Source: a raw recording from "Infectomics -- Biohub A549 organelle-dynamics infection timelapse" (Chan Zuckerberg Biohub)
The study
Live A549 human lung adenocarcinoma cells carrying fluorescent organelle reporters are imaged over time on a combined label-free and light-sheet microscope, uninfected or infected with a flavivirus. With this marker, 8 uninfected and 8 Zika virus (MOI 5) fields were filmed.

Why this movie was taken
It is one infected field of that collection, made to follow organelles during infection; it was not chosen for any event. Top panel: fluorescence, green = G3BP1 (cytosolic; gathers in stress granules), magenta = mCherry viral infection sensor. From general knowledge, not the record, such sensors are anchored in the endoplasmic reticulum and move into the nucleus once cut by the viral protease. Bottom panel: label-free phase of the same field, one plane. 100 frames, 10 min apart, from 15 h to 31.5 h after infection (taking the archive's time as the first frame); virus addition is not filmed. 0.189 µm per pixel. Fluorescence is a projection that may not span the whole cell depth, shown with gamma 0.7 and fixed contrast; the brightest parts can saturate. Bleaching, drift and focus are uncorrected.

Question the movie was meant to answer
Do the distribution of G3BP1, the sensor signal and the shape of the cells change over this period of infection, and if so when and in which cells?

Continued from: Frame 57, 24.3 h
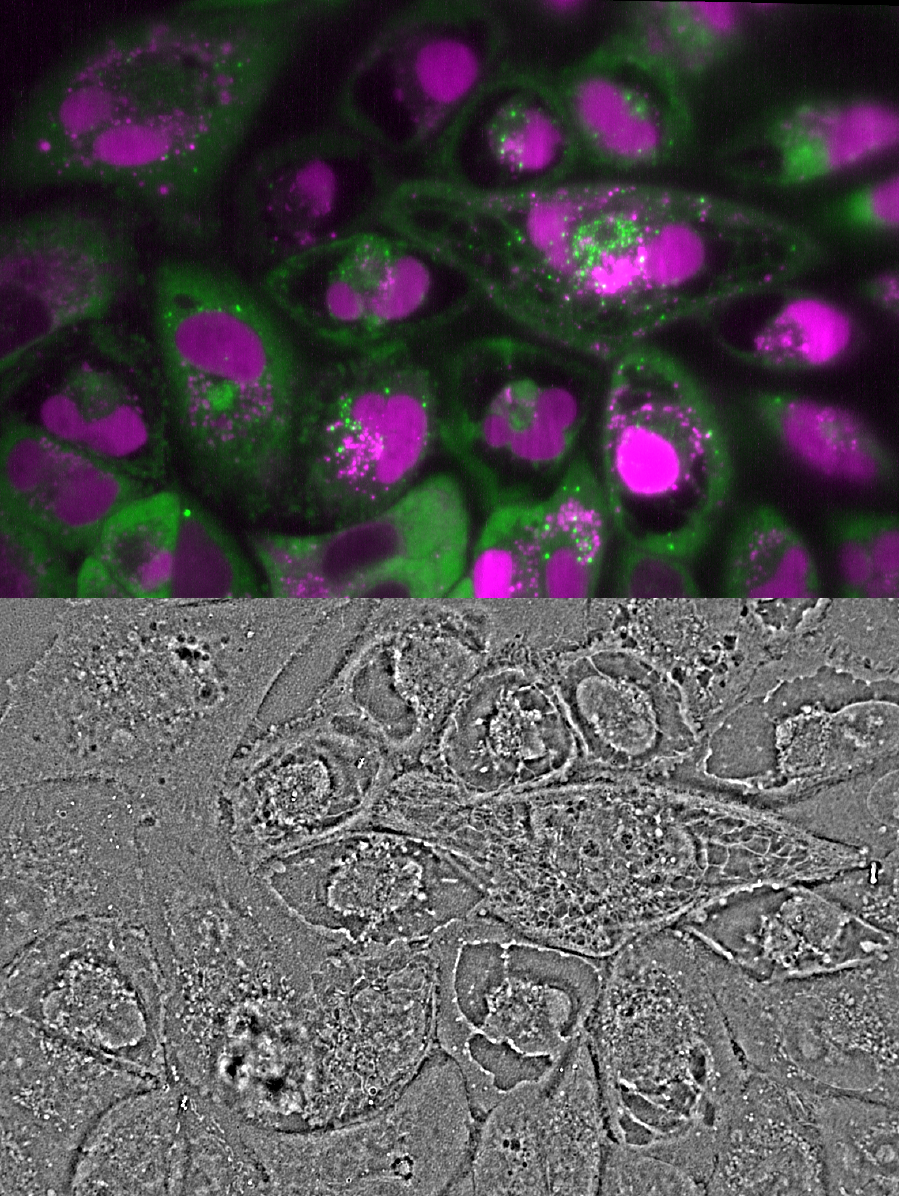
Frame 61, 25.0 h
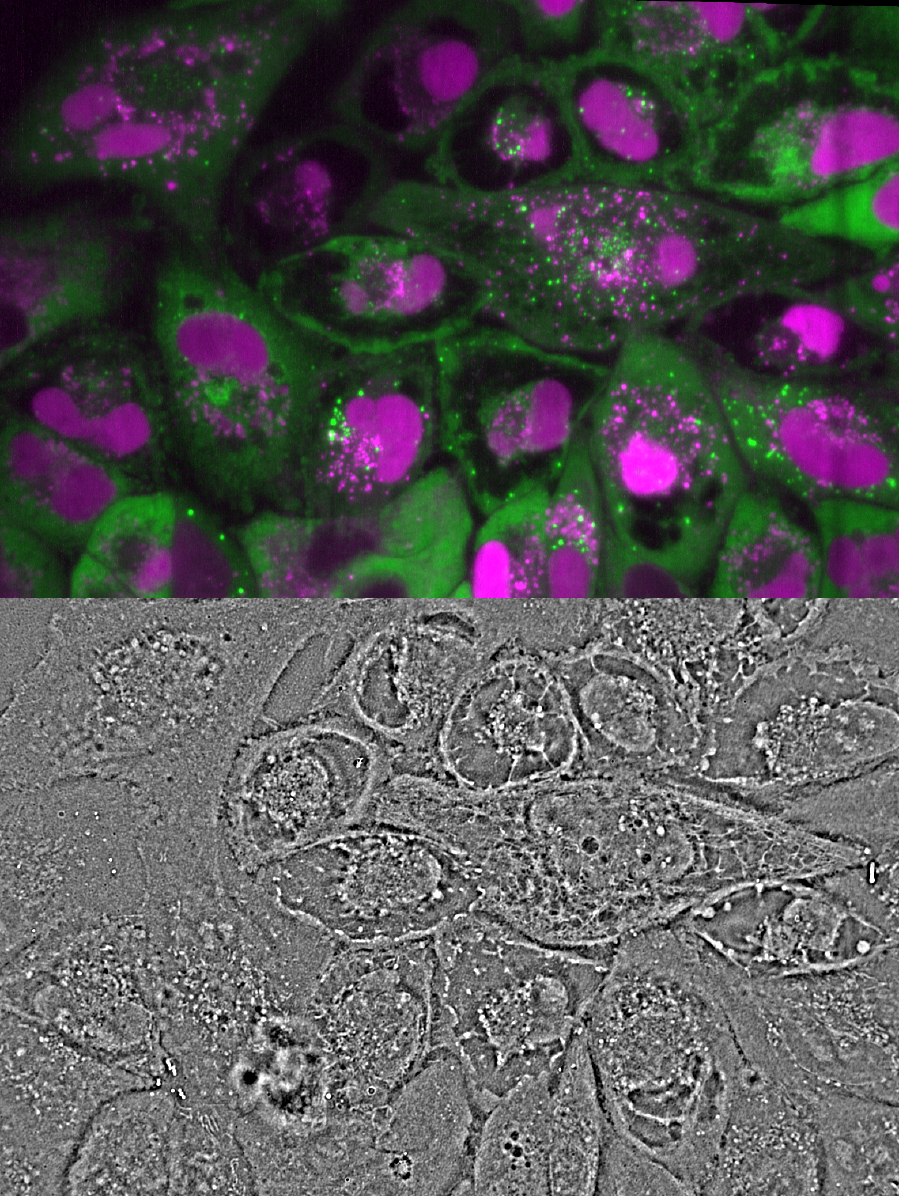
Stress-granule assembly returns in a cell that had already cleared it: the spread cell right of the round-nucleus cell, which had a brief burst near 19 h, has only faint G3BP1 specks at 24.5-24.7 h but many larger, brighter foci by 25.0 h. Their continued growth after the imaged depth settles makes condensation likelier than a focus effect. The cell stays flat without obvious large vacuoles, and its nucleus is now well filled with sensor. Small foci also become clearer in the thin G3BP1 rim of the vacuolated cell below the central one, again showing that the two responses can coexist. What stalls translation remains unseen; viral stress is only a probable trigger.

Vacuolation begins to reverse in other cells. The clear space in the bright upper-right cell narrows and G3BP1 re-enters it by 24.8-25.0 h, while the bounded ring around the left-edge cell's nucleus fades in phase. Because phase changes too, the fluorescence depth shift cannot explain this; the compartments are probably shrinking or emptying.

The imaged depth returns toward the flat cell bases by 24.7 h, so the central cell's smaller nuclear profiles and more scattered puncta need not reflect shrinkage or transport.

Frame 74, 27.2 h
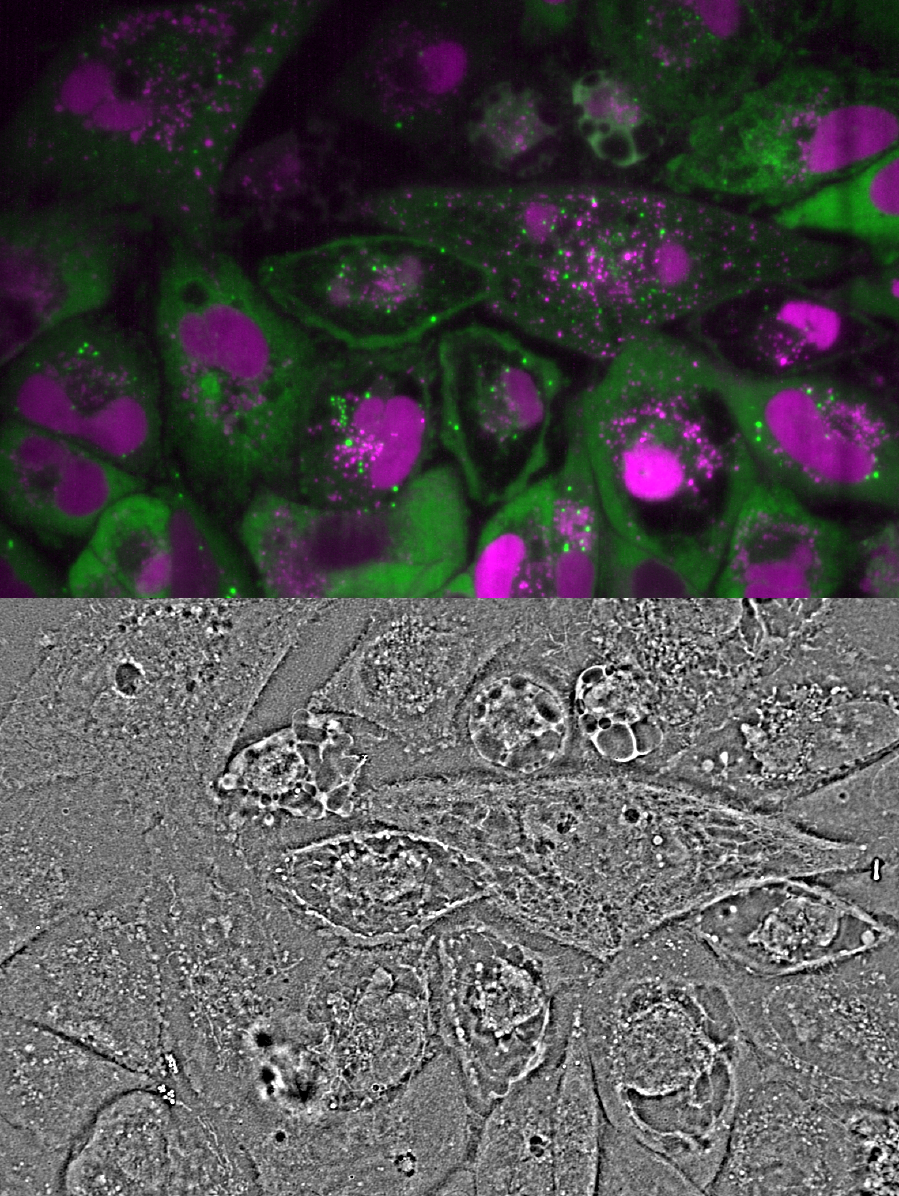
Vacuolated cells now diverge: some collapse and die, others recover their cytosol. The two upper cells, vacuolated since about 18.5 h, still have distinct sensor-filled nuclei at 26.5 h. By 26.8 h both have shrunk: G3BP1 outlines bubble-like compartments in the right one, and sensor no longer fills a sharp nucleus in either. Nuclear-envelope failure probably lets the sensor disperse. The left one then fades by 27.2 h as its phase outline persists, suggesting membrane rupture. The vacuolated cell to their lower left crumples by 27.2 h too. Vacuolation thus lasts hours and collapse takes tens of minutes, resembling the paraptosis-like death reported for Zika in other cells [PMC7508361].

In contrast, G3BP1 refills much of the upper-right cell, the left-edge cell's clear ring has gone by 25.2 h and foci appear there, and the large space in the G3BP1-poor cell near the top shrinks until little remains by 26.5 h. Vacuolation is therefore not a one-way path. The cell below the central one is contracting, while the round-nucleus cell's clear spaces extend around its nucleus.

Death also takes a cell without obvious large vacuoles: the lobed-nucleus cell at the lower-right corner is flat at 26.3 h and a blebbing body at 26.5 h, resembling apoptosis. Stress granules can recede without death: most foci in the spread cell right of the round-nucleus cell are gone by 25.7 h, leaving a few peripheral ones.

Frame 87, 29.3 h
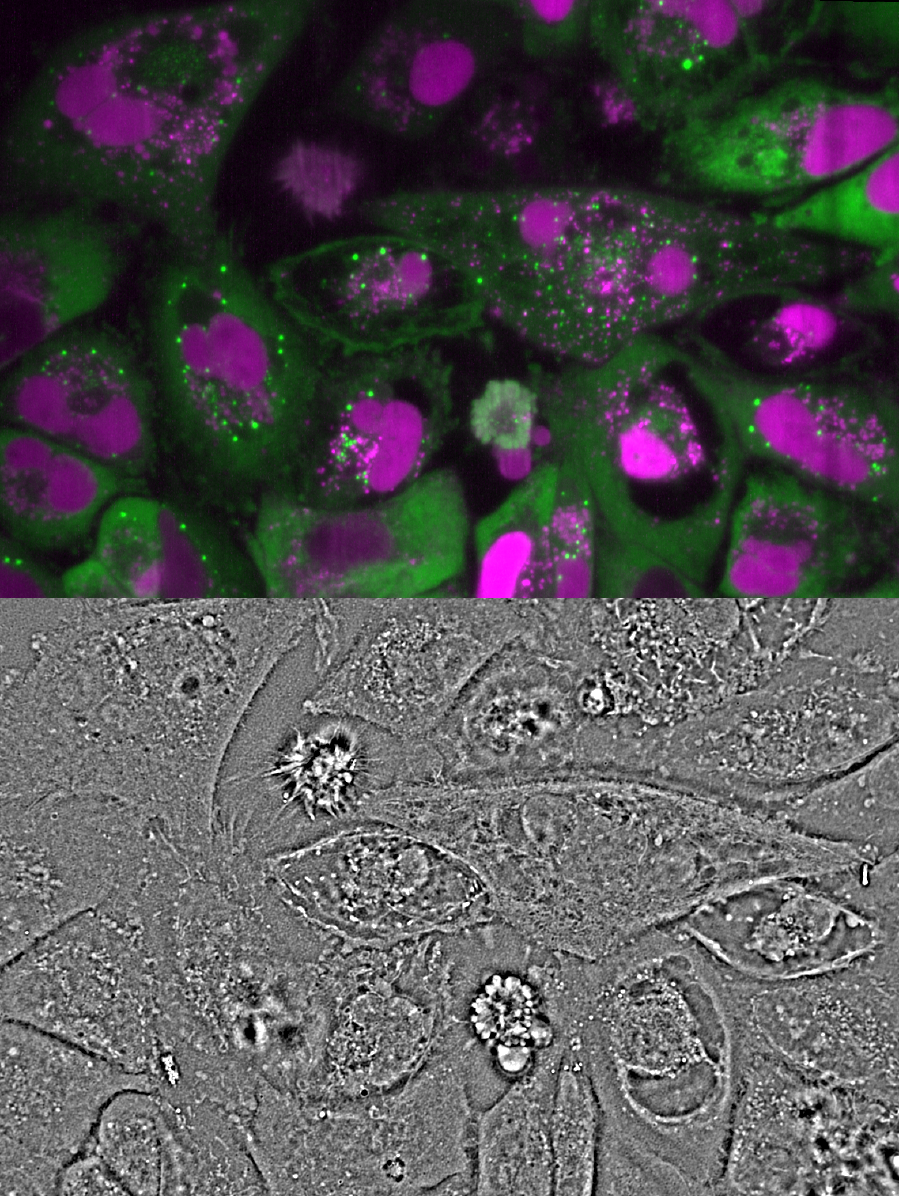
Vacuolated cells reach different endpoints. The cell below the central one loses its spread shape by 27.3 h, retracts into G3BP1-filled projections and blebs, and is a compact, lobed body by 29.0-29.3 h beside separate sensor-filled bodies, probably nuclear fragments. That late stage resembles apoptosis, so vacuolation need not end in purely paraptosis-like death. Its G3BP1 dims around 28.3 h but returns, so fading of a collapsed cell may reflect movement out of the imaged depth and does not by itself show rupture. The two upper cells balloon and fade to sensor puncta, more consistent with lysis, while their crumpled neighbour becomes a spiky remnant with dispersed sensor. The upper-right cell instead stays spread with its cytosol largely restored, and the round-nucleus cell remains attached although its clear spaces merge and widen.

Stress granules again cycle separately from death. The broad cell at the bottom, whose nucleus had stayed as sensor-poor as uninfected ones, gains foci from 28.3 h; they are fewer and larger at 29.0 h and mostly gone by 29.3 h, while it stays spread. Its nuclear sensor rises modestly over the same period, which could mean that viral protease is only now becoming active, although its nucleus lies partly out of depth. Persistent foci reappear in the left-centre cell by 28.0 h.

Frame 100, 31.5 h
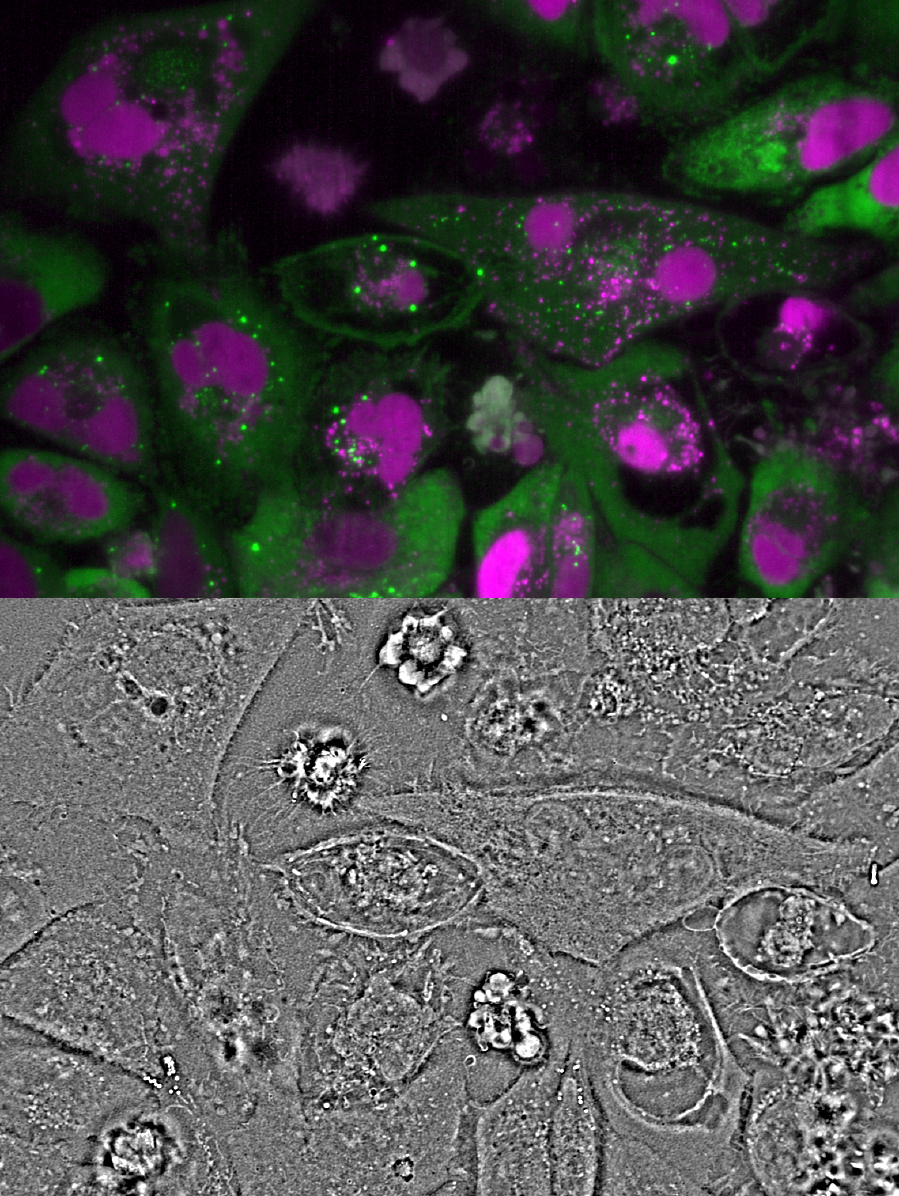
Death now comes quickly to cells that had shown recovery. The spread cell right of the round-nucleus cell, which had cleared most stress granules by 25.7 h and never showed large vacuoles, is still flat with a few foci and a sensor-filled nucleus at 30.3 h. By 30.5 h it is a ring of blebs around a shrunken nucleus, by 30.7-30.8 h its nuclear sensor has dispersed, and by 31.2-31.5 h little remains but sensor puncta. That speed suggests apoptosis followed by lysis, so its earlier recovery from stress granules was only temporary survival. The G3BP1-poor cell near the top, whose large vacuoles had resolved hours earlier, retracts from 29.7 h and blebs by 29.8 h as its nuclear sensor disperses, so losing vacuoles did not save it. A small G3BP1-rich low left cell collapses by 30.7 h.

Vacuolation can instead be endured: the round-nucleus cell stays attached, the refilled upper-right cell stays spread, and the rim-like cell right of the central one rounds slowly as its nucleus shrinks. The broad bottom cell forms foci again along its lower margin from about 29.8 h and has few by 31.2 h, although it meets the edge of the field. Responses thus remain cell-specific. Uninfected fields of this collection lack this sequence of vacuoles and collapse, which points to infection as the main cause, though no single cell's death is proved to be viral.

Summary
Zika remodels and translates on ER membranes, where its protease can cut the sensor and release mCherry to nuclei, while G3BP1 condenses when translation stalls. At 15.0 h most cells were spread, with diffuse G3BP1 and sensor already in many nuclei. Three cells divided between 15.3 and 18.0 h. G3BP1 foci, probably stress granules, assembled and often receded in individual cells throughout. From about 18 h, large clear compartments displaced cytosol in a growing subset, leaving a G3BP1 rim and a perinuclear core in the most affected by 22.5-23.2 h. These are probably swollen, merging ER-derived vacuoles. In several cells they later shrank and G3BP1 returned, notably at the upper right, at the left edge and near the top between 24.8 and 26.5 h. Cells without obvious large vacuoles died near 18.8 h, 26.5 h and 30.5 h. The vacuolated upper pair collapsed at 26.7-27.2 h, and the cell below the central one became a lobed body by 29.0 h. Other cells died between 29.7 and 31.5 h. Several vacuolated cells and many spread cells remained attached at 31.5 h.

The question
All three change, in different cells at different times. G3BP1 gives way to clear spaces from about 18.2 h in the upper cells and later in central ones (19.8 and 23.2 h frames), and foci appear in scattered cells throughout. Shape changes first through divisions, then through vacuolation, partial recovery and collapse (27.2 and 31.5 h frames). The sensor was already nuclear in many cells at 15.0 h, so their onset was missed, but a late onset was filmed: the nucleus of the spread cell right of the round-nucleus cell roughly doubled its sensor between 18 and 22 h. The broad bottom cell may have followed, more weakly, from about 28 h. Apparent sensor changes in the central cell are largely shifts in imaged depth. In two uninfected fields of the same collection, nuclei stayed mostly sensor-poor, bright G3BP1 spots were several-fold fewer, and large clear spaces were not seen; two other infected fields from this well showed nuclear sensor, foci, vacuoles and death. Infection is therefore the likely cause overall, though these fields represent only one uninfected and one infected well.

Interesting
First, vacuolation can reverse, and reversal does not fix fate. The upper-right cell refilled with cytosol from 24.8 h and stayed spread to the end, whereas the G3BP1-poor cell near the top lost its large vacuoles by 26.5 h and died at 29.8 h. The upper pair collapsed after about 8 h of vacuolation, while the cells left and right of the central one stayed attached for over 11 h. Vacuolation may therefore be separable from the death decision. I am fairly confident of the reversal, because phase and G3BP1 agree, but not of its cause; ER and lysosome markers, viral RNA staining and death inhibitors would help.

Second, bursts of G3BP1 foci may mark early viral activity. The spread cell right of the round-nucleus cell had a burst at 19.0 h, just before its main rise in nuclear sensor, and the broad bottom cell had one at 28.3-29.0 h as its weaker rise began; both formed foci again later. Bystander cells can also form such granules in response to infected neighbours in another virus system [PMC8976915]. Confidence is low to moderate, from two cells; viral RNA imaging with a translation reporter and PKR or eIF2α perturbation would test it.

Third, sister cells share some responses but not always fate. The pale upper cell's daughters both vacuolated by 18.5 h and collapsed by 26.8 h. The low cell's daughters both formed foci within an hour of division, yet one died at 18.8 h and the other stayed spread to 31.5 h. Inherited viral load may set the response while chance or position sets the outcome; lineage tracking of many pairs would test it.

